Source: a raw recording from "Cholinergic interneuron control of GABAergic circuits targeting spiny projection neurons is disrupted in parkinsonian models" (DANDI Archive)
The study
The authors ask how striatal cholinergic interneurons, which release acetylcholine, act on GABAergic interneurons that regulate spiny projection neurons, comparing control mice with mouse models of Parkinson's disease.

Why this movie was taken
It is one of many repeated trials, in several fields, slices and mice, collected to measure electrically evoked acetylcholine release in control and model animals. It was not chosen for what it shows and may be uneventful. This is a Parkinson's model male mouse (C57BL/6; keyword dopamine depletion; mouse 2, slice 1, field 1, trial 2): a live 280 µm sagittal slice, two-photon imaging at 920 nm. GRAB-ACh3.0 is a membrane sensor that brightens when it binds extracellular acetylcholine. Left: fluorescence. Right: dF/F against the 3 s before the pulse, black -20% to white +150%. The field is a disc 50 µm across; black corners and central dot are unscanned. One electrical pulse is logged at 4.95 s, from a bipolar electrode outside the field. The clip has 162 frames, 0 to 8.271 s (about 0.051 s apart), smoothed over 3 frames and in space, so onset is slightly blurred and the flicker is photon noise. Motion and bleaching are uncorrected; the view may be rotated or mirrored. No structures are labelled.

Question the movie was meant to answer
Does the acetylcholine sensor signal change around a single electrical pulse, and if so when, where, how much and for how long?

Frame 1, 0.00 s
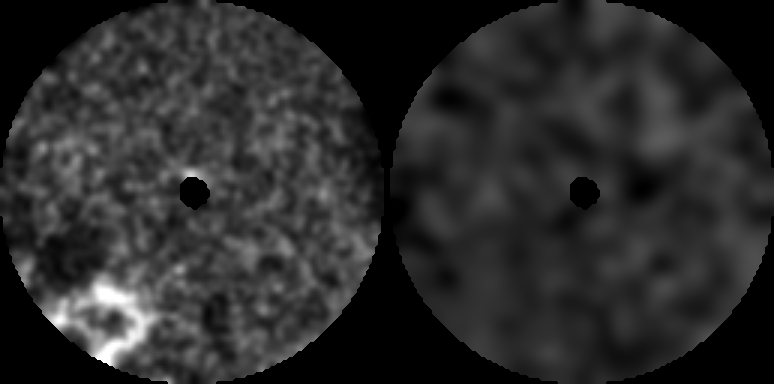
Striatal neuropil fills this 50 µm field: a dense felt of dendrites and axons, presumably including the branching axons of cholinergic interneurons. These neurons make up only a few percent of striatal cells, yet in other work they fire spontaneously in slices and their axons supply most striatal acetylcholine, which acts on muscarinic and nicotinic receptors until acetylcholinesterase destroys it within milliseconds. GRAB-ACh3.0, built on a muscarinic receptor, sits in the membrane and reports the acetylcholine reaching it outside the cell. The fine, fairly even fluorescence therefore comes from many thin processes, while one cell at the field's edge carries much more sensor, forming a bright ring around a dim interior, as expected of a soma labelled at its surface. The dark round patch beside it is probably an unlabelled cell body or a vessel.

The coming pulse should depolarise local axons and may release acetylcholine directly, or indirectly through other inputs. Dopamine normally restrains cholinergic interneurons through D2 receptors, so its loss could alter release, though one trial cannot test that. For now the tissue appears to be at rest. Average dF/F starts about 9% above the reference level, with weak patches consistent with photon noise on top; unbleached sensor at the start of the scan could give this offset without any extra acetylcholine. Any tonic acetylcholine is hidden in the baseline, because dF/F shows only departures from it.

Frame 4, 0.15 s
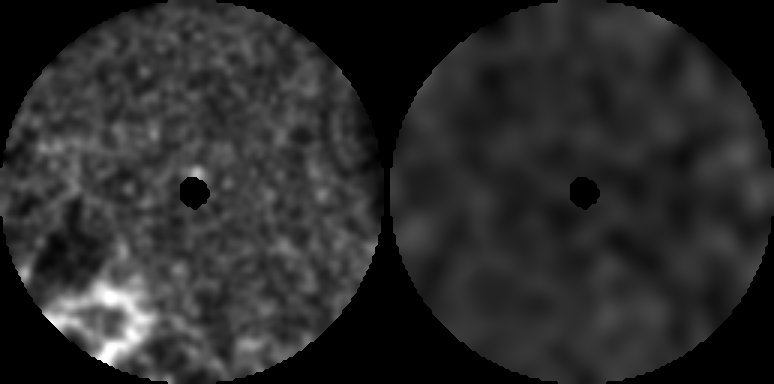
The striatal neuropil stays at rest, with no acetylcholine transient above the noise. The weak dF/F patches shift between frames without growing or spreading, and both the sensor-rich cell and the neuropil around it sit at the same small offset, about 8% above the reference level, with no step in either.

This quiet does not mean the cholinergic axons are silent. If local interneurons are pacemaking, as they do in other slices, their unsynchronised spikes would each release a little acetylcholine from scattered sites, and acetylcholinesterase would probably clear most of it before it built up across the field. GRAB-ACh3.0 also unbinds slowly, over hundreds of milliseconds or more in other work, so it would blend such releases into a steady baseline. Low release or insufficient sensitivity would look the same, so 0.15 s cannot separate them. A synchronous volley, such as the pulse may trigger, should be easier to detect.

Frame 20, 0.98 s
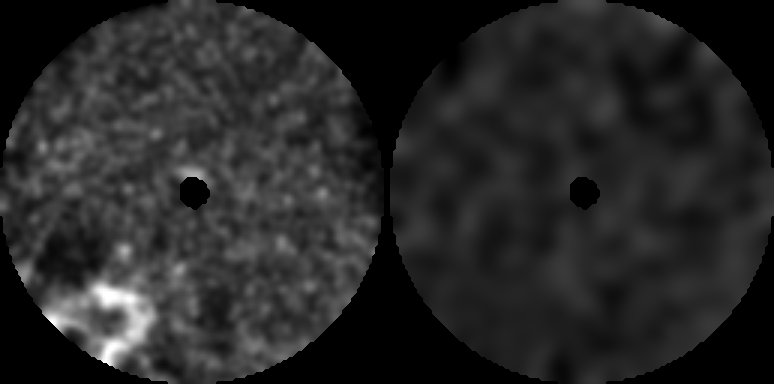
The striatal neuropil stays at rest for this first second, with no acetylcholine rise shared across the field or held at one site. The strongest local patch, at the field's edge, reaches nearly +40% at 0.41 s and is gone by 0.57 s. A real burst might be expected to fade over more frames, because GRAB-ACh3.0 lets go of acetylcholine slowly, so photon noise in the dim edge neuropil is the likelier cause. The sensor-rich cell keeps its bright rim and shows no transient of its own.

The baseline is not flat, however. Average dF/F slides from about +9% to +3 to 4% over this second, and the sensor-rich cell loses a similar fraction, so the whole field is dimming together. Bleaching of the most exposed sensor explains that shared loss more simply than a fall in tonic acetylcholine, though this frame cannot rule out the latter. If cholinergic interneurons are firing here, nothing suggests they are synchronised strongly enough to produce a visible spontaneous wave.

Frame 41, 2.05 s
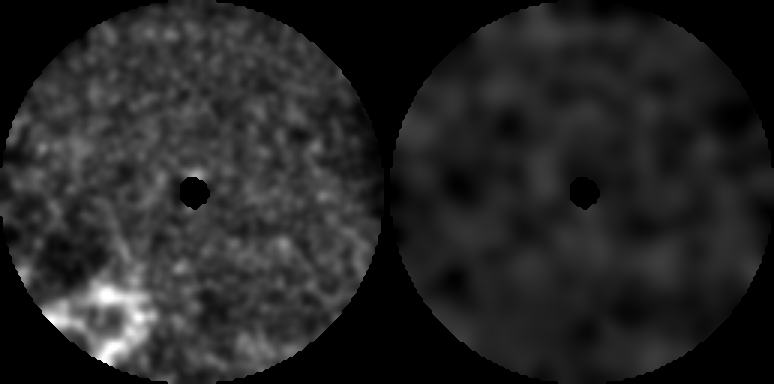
The striatal neuropil remains at rest through two seconds, with no acetylcholine transient in the field or on the sensor-rich cell. Weak dF/F patches appear in different places from one moment to the next and none persists or spreads, so they still look like photon noise. The cell's bright rim and the neighbouring dark patch keep their shape and place, so the tissue is not visibly swelling or drifting.

The longer quiet adds some weight to asynchronous or weak release. Cholinergic interneurons in other slices fire at about 2 to 3 spikes per second, and nearer 2 after dopamine lesion (PMC7380940), so an active one would probably have fired more than once by now. If the local axons did so, no single spike produced a rise visible here. The 3 s reference window has just begun. The tissue enters it without a step, but its average fluorescence is still sliding, from +3 to 4% at 0.98 s to about +1.5% at 2.05 s, more slowly than in the first second. A smooth, slowing loss like this suits bleaching, so the pulse will have to be judged against a gently falling baseline.

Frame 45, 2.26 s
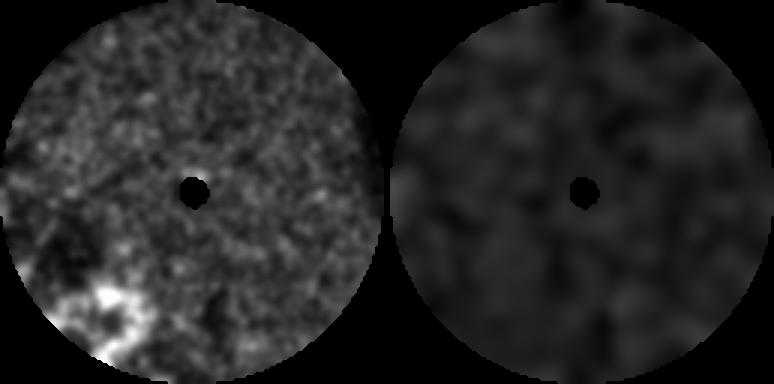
The striatal neuropil stays at rest, with no acetylcholine release that can be told from noise. The one candidate is a weak patch of neuropil beside the unscanned centre, a few micrometres wide, which rises at 2.11 s, is strongest at 2.16 s and has merged back into the background by 2.26 s. A single axonal release site could in principle make so small a spot, because acetylcholinesterase limits how far acetylcholine spreads. GRAB-ACh3.0 should then fade gradually as it unbinds, yet this patch lasts about three frames, which is what one noisy frame would give after the three-frame smoothing, and fewer pixels are averaged beside the gap.

The sensor-rich cell and the rest of the neuropil show no matching rise, so nothing points to cholinergic axons firing together. Isolated release too small to detect remains possible.

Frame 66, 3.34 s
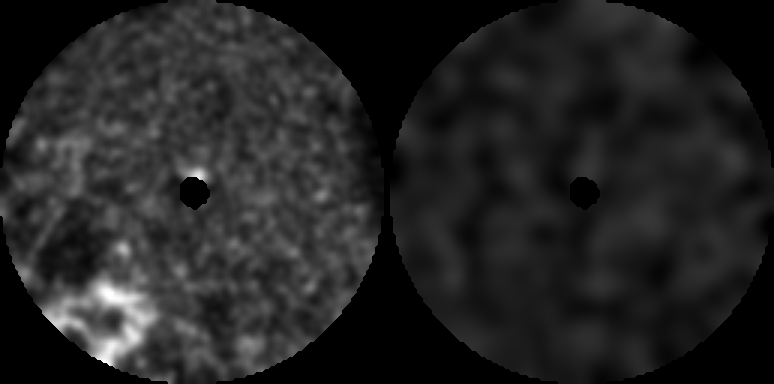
The striatal neuropil is still at rest, and the cholinergic axons show no coordinated release over this second. Patches in dF/F dip below baseline about as readily as they rise above it, and none holds its place from one moment to the next. Acetylcholine release should push GRAB-ACh3.0 upward and then let it decay slowly, so this balanced flicker fits photon noise better than scattered release. The neuropil beside the unscanned centre, where the earlier candidate spot appeared, now includes a dip at 2.98 s, which further weakens the case for a release site there.

The sensor-rich cell keeps its bright rim with no sustained dF/F change. These moments lie inside the reference window, so their average is near zero by construction, but the field still loses a little, from about +1.5% at 2.05 s to just below zero at 3.34 s. That slow, shared slide is roughly 1 to 2% per second and has no upward break, so it looks like continued bleaching rather than a change in cholinergic firing.

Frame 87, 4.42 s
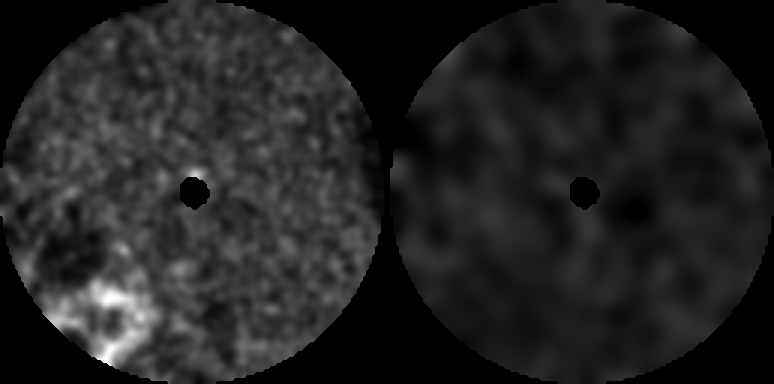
The striatal neuropil remains at rest through 4.42 s, about half a second before the pulse, and the cholinergic axons still show no release that stands out from noise. Beside the unscanned centre, a faint rise at 4.21 s gives way to a dip nearby at 4.42 s; sensor binding acetylcholine would not be expected to swing below baseline like this, so photon noise fits better. The sensor-rich cell stays near baseline too.

The tissue therefore appears to approach the pulse without a recent burst. That matters because, in other work, a preceding release can depress the next one, through vesicle depletion or muscarinic autoreceptors on cholinergic terminals. Any such depression here would have to come from ongoing, undetected firing or from an earlier trial. A rise after 4.95 s, if it comes, would be hard to mistake for a continuing spontaneous event.

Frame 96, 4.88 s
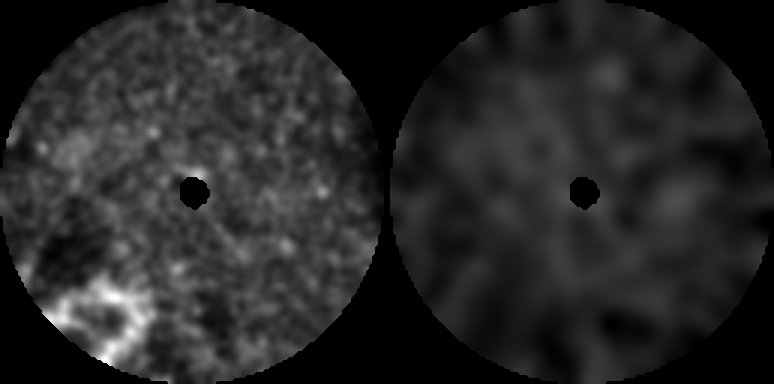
The striatal neuropil stays at rest until about 4.83 s, then brightens faintly over much of the field at 4.88 s, possibly the first trace of acetylcholine evoked by the pulse. Until then, small rises and dips come and go without building. The new rise is still weak, but it differs from that flicker because neuropil on both sides of the unscanned centre lifts together, most evenly between the centre and the edge above the dark patch. The sensor-rich cell shows no clear rise of its own.

This frame is labelled just before the 4.95 s pulse, but the three-frame smoothing probably mixes in light from the following scan, which would include it. That makes early evoked release more likely than cholinergic axons firing together beforehand, though a spontaneous event, a stimulus artefact or slight tissue movement cannot be excluded. True acetylcholine binding should strengthen over the next frames and then fade slowly as GRAB-ACh3.0 unbinds; noise or an artefact should vanish.

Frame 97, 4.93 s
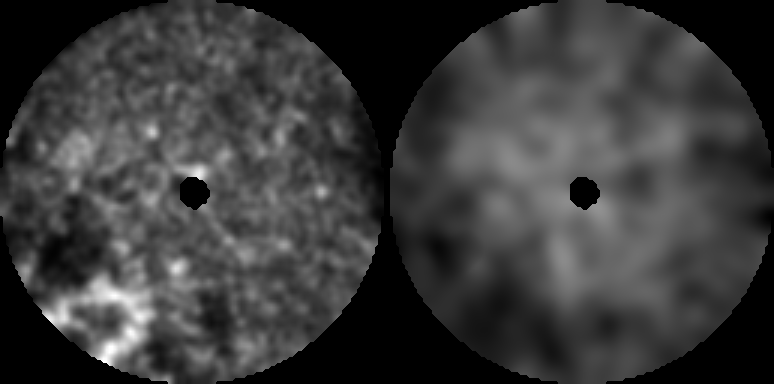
The cholinergic axons now appear to be releasing acetylcholine together: average dF/F across the neuropil jumps to about +30%, from a faint lift at 4.88 s and well beyond the earlier flicker. The rise strengthens as evoked release should, and the cells keep their place, so single-frame noise and movement become unlikely. The label still precedes 4.95 s by about 20 ms, but a scan beginning then would span the pulse and smoothing blurs onset, so the pulse is the probable trigger.

Neuropil on all sides of the centre rises, but unequally: about +45 to 55% near the unscanned centre and only about +20% at the field's edge. Other recordings from this study, including a control mouse, show the same centre-first pattern, so it probably reflects when each ring was scanned relative to the pulse rather than acetylcholine spreading outward. The pulse could excite cholinergic axons directly or recruit them through glutamatergic inputs; this frame cannot say which.

The sensor-rich cell and the dark patch beside it stay nearer baseline, at about +5 to 10%. Lying in the outer field explains part of that, but neuropil at the same distance has risen further. Perhaps fewer release sites face that cell, or sensor inaccessible to acetylcholine inflates its baseline and dilutes dF/F.

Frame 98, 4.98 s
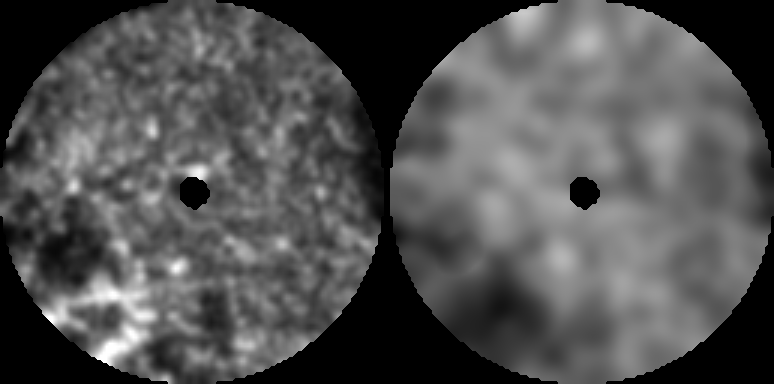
The cholinergic axons' release now registers across nearly the whole neuropil, with GRAB-ACh3.0 averaging about +60% above baseline and most places between +50 and +70%, about double the previous frame. This is the first frame labelled after the pulse, and the continued climb supports evoked release over a brief artefact. A three-frame average turns even an abrupt step into such a ramp, so binding was probably faster than it looks.

Neuropil near the field's edge, which lagged at 4.93 s, has largely caught up, at about +55% against nearly +70% around the centre. Acetylcholine could have spread or been released later there, but because other recordings show the same order, scanning edge and centre at different moments around the pulse is the likelier reason. The small hot spots are not yet reliable release sites.

The sensor-rich cell remains the weakest responder, at about +20% overall and less on its bright rim, while outer neuropil is near +57%. That contrast now looks consistent, and fits either little acetylcholine reaching its membrane or much of its sensor sitting inside the cell, unable to respond.

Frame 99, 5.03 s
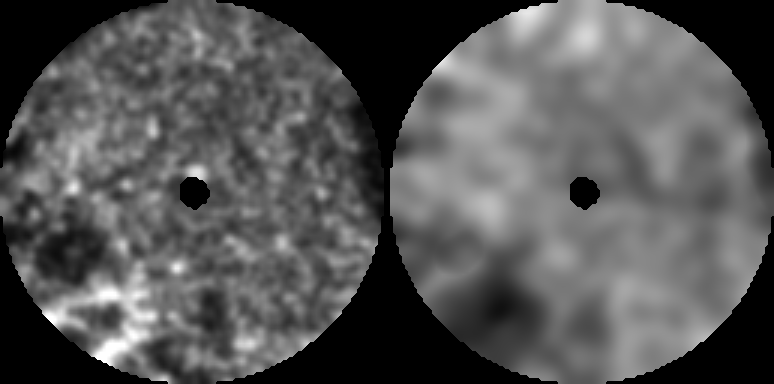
The acetylcholine response has nearly stopped growing: across the neuropil GRAB-ACh3.0 averages about +66%, against +61% one frame ago, so the steep rise has given way to a plateau within about 0.1 s of the pulse. The levelling suggests that one brief volley released most of the acetylcholine. Acetylcholinesterase may already be clearing it while the sensor, slow to unbind, keeps reporting it.

The balance within the field shifts a little. Neuropil around the unscanned centre eases to roughly +60%, while neuropil toward the edge above the dark patch reaches about +80 to 90%, and some dim rim spots go higher. Later release or diffusion outward could do this, but so could scan timing, smoothing and noise, so it is not yet evidence of a travelling wave.

The sensor-rich cell now shows a small rise of its own, about +25% over its whole outline but only about +10% on the bright rim. The added light is much the same over its dim and bright parts, apart from the very brightest, which gain less. That is what overlying or touching neuropil would add, so little of the cell's own sensor seems to be responding.

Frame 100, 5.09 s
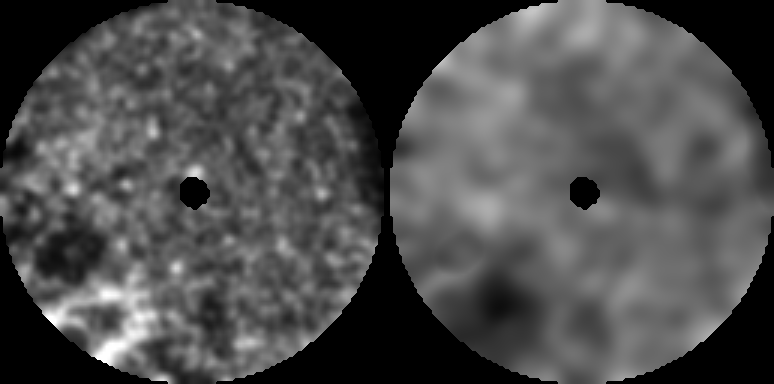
The acetylcholine response has passed its peak: GRAB-ACh3.0 across the neuropil eases from roughly +65 to 70% to about +50 to 55%, so the plateau at 5.03 s was brief. Cholinergic axons are evidently not sustaining release at its initial level. Acetylcholinesterase is probably removing free acetylcholine faster than it is replaced, and sensor molecules are unbinding. Because the sensor lags, the transmitter itself has probably fallen further than this signal.

The fall is uneven. Neuropil in a band beside and beyond the unscanned centre drops to about +25 to 40%, while a patch between the centre and the dark round patch holds near +80 to 90%. Fewer release sites or faster clearance could explain the weak band, but three-frame smoothing carries the same noise across neighbouring frames, so its persistence is not yet proof.

The sensor-rich cell's small signal falls too, to roughly +20% over its outline and +6% on its rim. It rises no further as the neuropil begins to fade, so the cell shows no delayed response.

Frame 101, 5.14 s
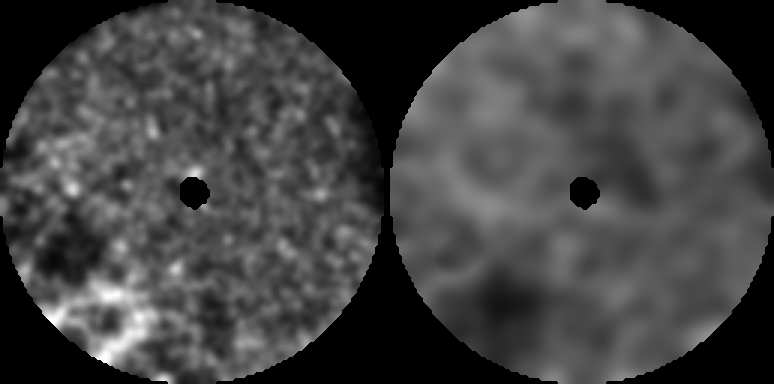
The acetylcholine response keeps fading across the neuropil: average GRAB-ACh3.0 slips from about +50 to 55% to roughly +40%, so the cholinergic axons show no second phase of release. Acetylcholinesterase has probably removed most of the evoked transmitter, leaving the sensor's unbinding to set much of the decline.

The signal has lost over a third of its peak in about 0.1 s, faster than I expected when I stressed slow unbinding. That slightly weakens my use of persistence to dismiss the brief spots before the pulse.

The patch between the centre and the dark round patch falls too, to about +60 to 65%, so release there is not outlasting the rest. The band beyond the centre stays weakest, near +20%, but smoothing still ties this frame to the last. The sensor-rich cell's small signal shrinks in step, to under +20% over its outline and only a few percent on its rim, making delayed spread of acetylcholine onto it less likely.

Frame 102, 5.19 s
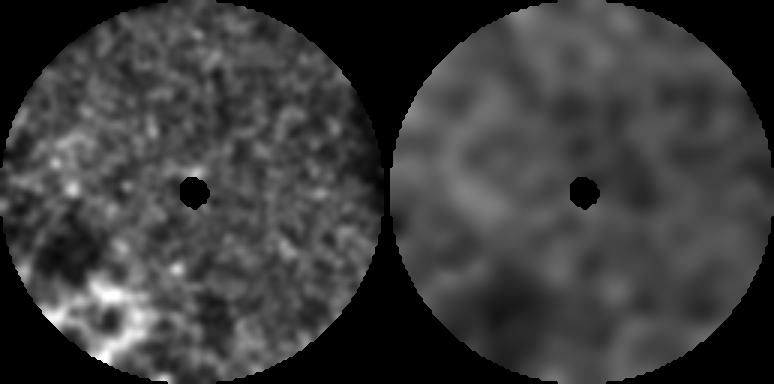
Acetylcholine clearance continues across the neuropil, and the cholinergic axons show no renewed release: average GRAB-ACh3.0 falls from about +40% to roughly +30%, a little under half its peak. Each recent frame has lost a similar fraction of what remained, suggesting a smooth decay with a time constant near 0.2 s. Sensor unbinding must limit how fast the signal can fall, but clearance probably shapes it too: in other striatal slices, slowing acetylcholinesterase lengthens the GRAB-ACh3.0 signal (PMC13449880).

The decline remains uneven. The patch between the centre and the dark round patch barely falls, to about +55 to 60%, while the weak band beyond the centre sinks to roughly +10 to 15%. This frame shares no scans with 5.03 s and only one with 5.09 s, so the contrast is less easily blamed on smoothing. Denser release sites or slower local clearance near the patch could explain it, but one trial cannot establish a hot spot. The sensor-rich cell's small signal goes on fading, to about +14% over its outline.

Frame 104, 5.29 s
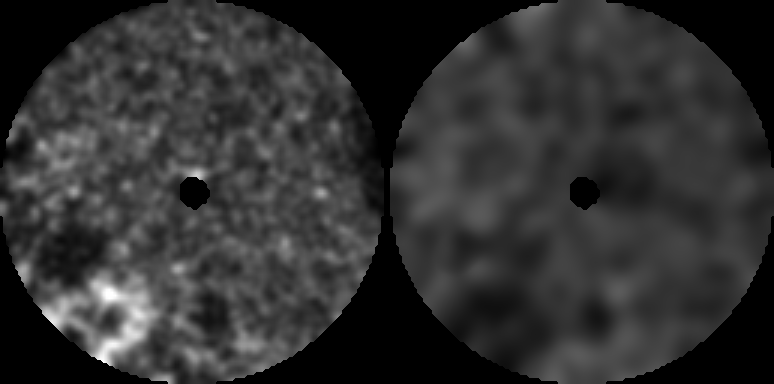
Acetylcholine is still clearing from the neuropil, and the cholinergic axons show no rebound or second volley: average GRAB-ACh3.0 falls from roughly +30% to a little under +20%. That matches the pace set by the earlier frames, with a time constant near 0.2 s, so one smooth process, enzymatic clearance feeding into sensor unbinding, still accounts for the decline.

The patch between the centre and the dark round patch now falls too, to about +35%, and stands out less from its surroundings. It therefore fades alongside the rest of the neuropil, which fits a larger initial response better than prolonged local release. The weak band beside the centre is only slightly above baseline, as expected where less acetylcholine was sensed.

The sensor-rich cell is back near baseline, having faded with the neuropil. A small dim spot in the neuropil beside it is also near baseline, perhaps another poorly labelled cell body, though few photons there make its dF/F unreliable.

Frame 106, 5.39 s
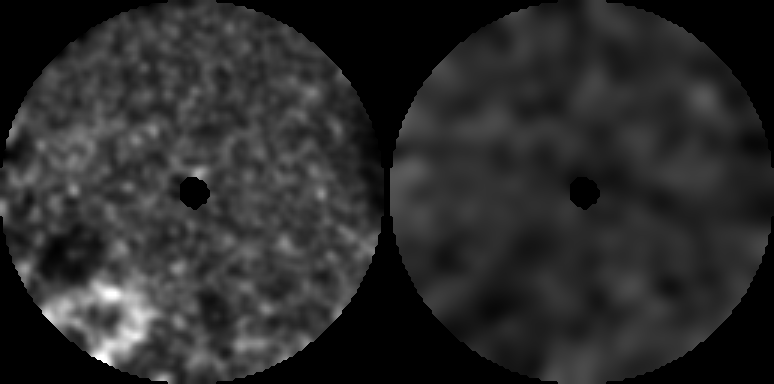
The neuropil is nearly back to rest: average GRAB-ACh3.0 falls from roughly +20% to about +10 to 12%, with no sign that the cholinergic axons have released again. The loss still fits a time constant near 0.2 s, so the same clearance and sensor unbinding probably continue, with no obvious slow tail yet.

The patch between the centre and the dark round patch has now faded into its surroundings. Its acetylcholine signal was therefore larger but not clearly longer-lasting, which argues against prolonged release there. A few spots near the field's edge remain around +30%, but one appears only in this frame, so noise is likely.

The sensor-rich cell stays near baseline and contrasts less now that the neuropil is approaching its level. The small dim spot nearby no longer stands out in dF/F, so its low value at 5.29 s was probably noise rather than an unresponsive cell.

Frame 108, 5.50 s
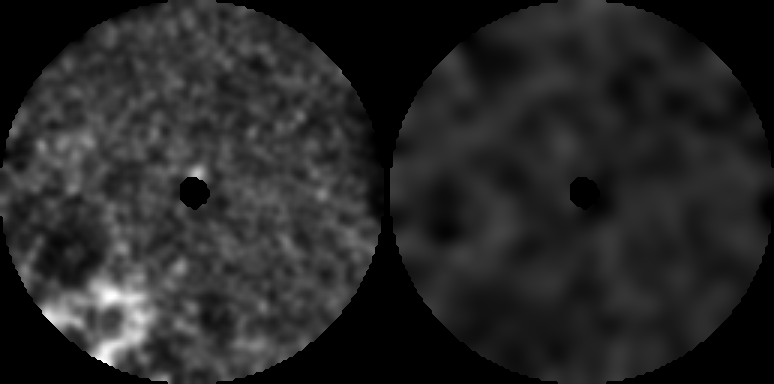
The neuropil is now almost back to rest: average GRAB-ACh3.0 falls from about +10 to 12% to only a few percent above baseline by 5.50 s, and the cholinergic axons show no further release. The evoked signal has largely gone within about 0.55 s of the pulse. This last step is at least as fast as the 0.2 s decay predicts, so there is no sign of a slow tail from lingering acetylcholine or asynchronous release.

Neuropil bordering the dark round patch fades to baseline at 5.45 s and dips to about -10% at 5.50 s. The dark patch keeps nearly the same area and the sensor-rich cell stays in place, so a focus shift that brings more of an unlabelled cell or vessel into view is not needed. Local loss of tonic acetylcholine, perhaps from a pause in cholinergic firing, could lower the sensor signal, but a pause should affect a wider area than this. A small dip in dim neuropil is close to what photon noise can produce.

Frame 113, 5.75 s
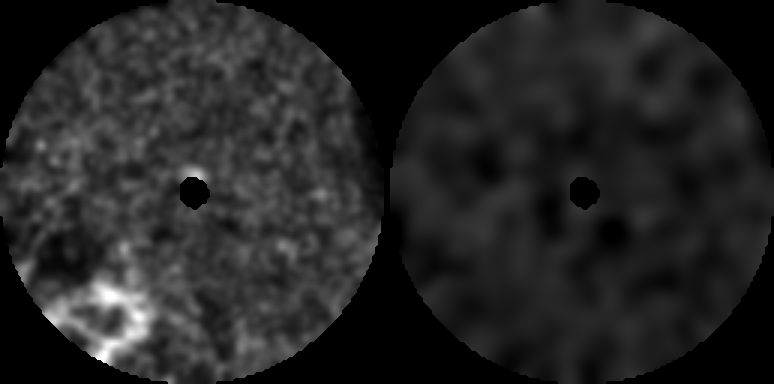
The neuropil has nearly returned to rest: average GRAB-ACh3.0 slips from a few percent above the reference to within 1% of it by 5.75 s, roughly 0.8 s after the pulse, and the cholinergic axons show no second release. Because the baseline was already about 2% below the reference just before the pulse, a residue of about 3% may remain. That could be the last bound sensor or a little lingering acetylcholine, but it is no larger than the uncertainty in a drifting baseline can explain. There is no field-wide undershoot. In other work cholinergic interneurons can pause after synchronous excitation, but a brief pause need not register here if tonic acetylcholine contributes little to the baseline.

Between the centre and the dark round patch, a weak rise to about +20% near 5.60 s fades by 5.75 s, while new dips form beside the centre. Such short-lived swings both ways fit noise better than renewed release. The dip bordering the dark patch has also gone by 5.65 s, which argues against a sustained local loss of acetylcholine. The sensor-rich cell stays near baseline.

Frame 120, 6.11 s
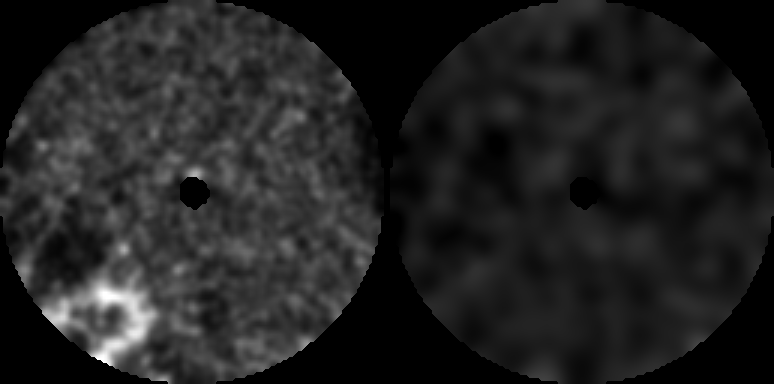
The neuropil settles fully between 5.75 and 6.11 s, and the cholinergic axons show no rebound or late second release: average GRAB-ACh3.0 slips the last few percent and by about 6.06 s matches its level just before the pulse, more than a second after it. This strengthens the reading of one brief volley followed by complete clearance and sensor unbinding. The remainder lost here is too small, beside the slow bleaching, to count as a separate tail, and no field-wide undershoot follows.

A faint rise in neuropil at the field's edge, clearest near 6.01 s, is gone by 6.11 s, and small dips elsewhere shift just as quickly. The dip over the outer part of the dark round patch at 5.81 to 5.86 s also fades; few photons come from there, so noise or slight movement explains it better than a local fall in acetylcholine. The sensor-rich cell keeps its rim and stays near baseline, so even a slow, delayed response on its membrane now looks unlikely.

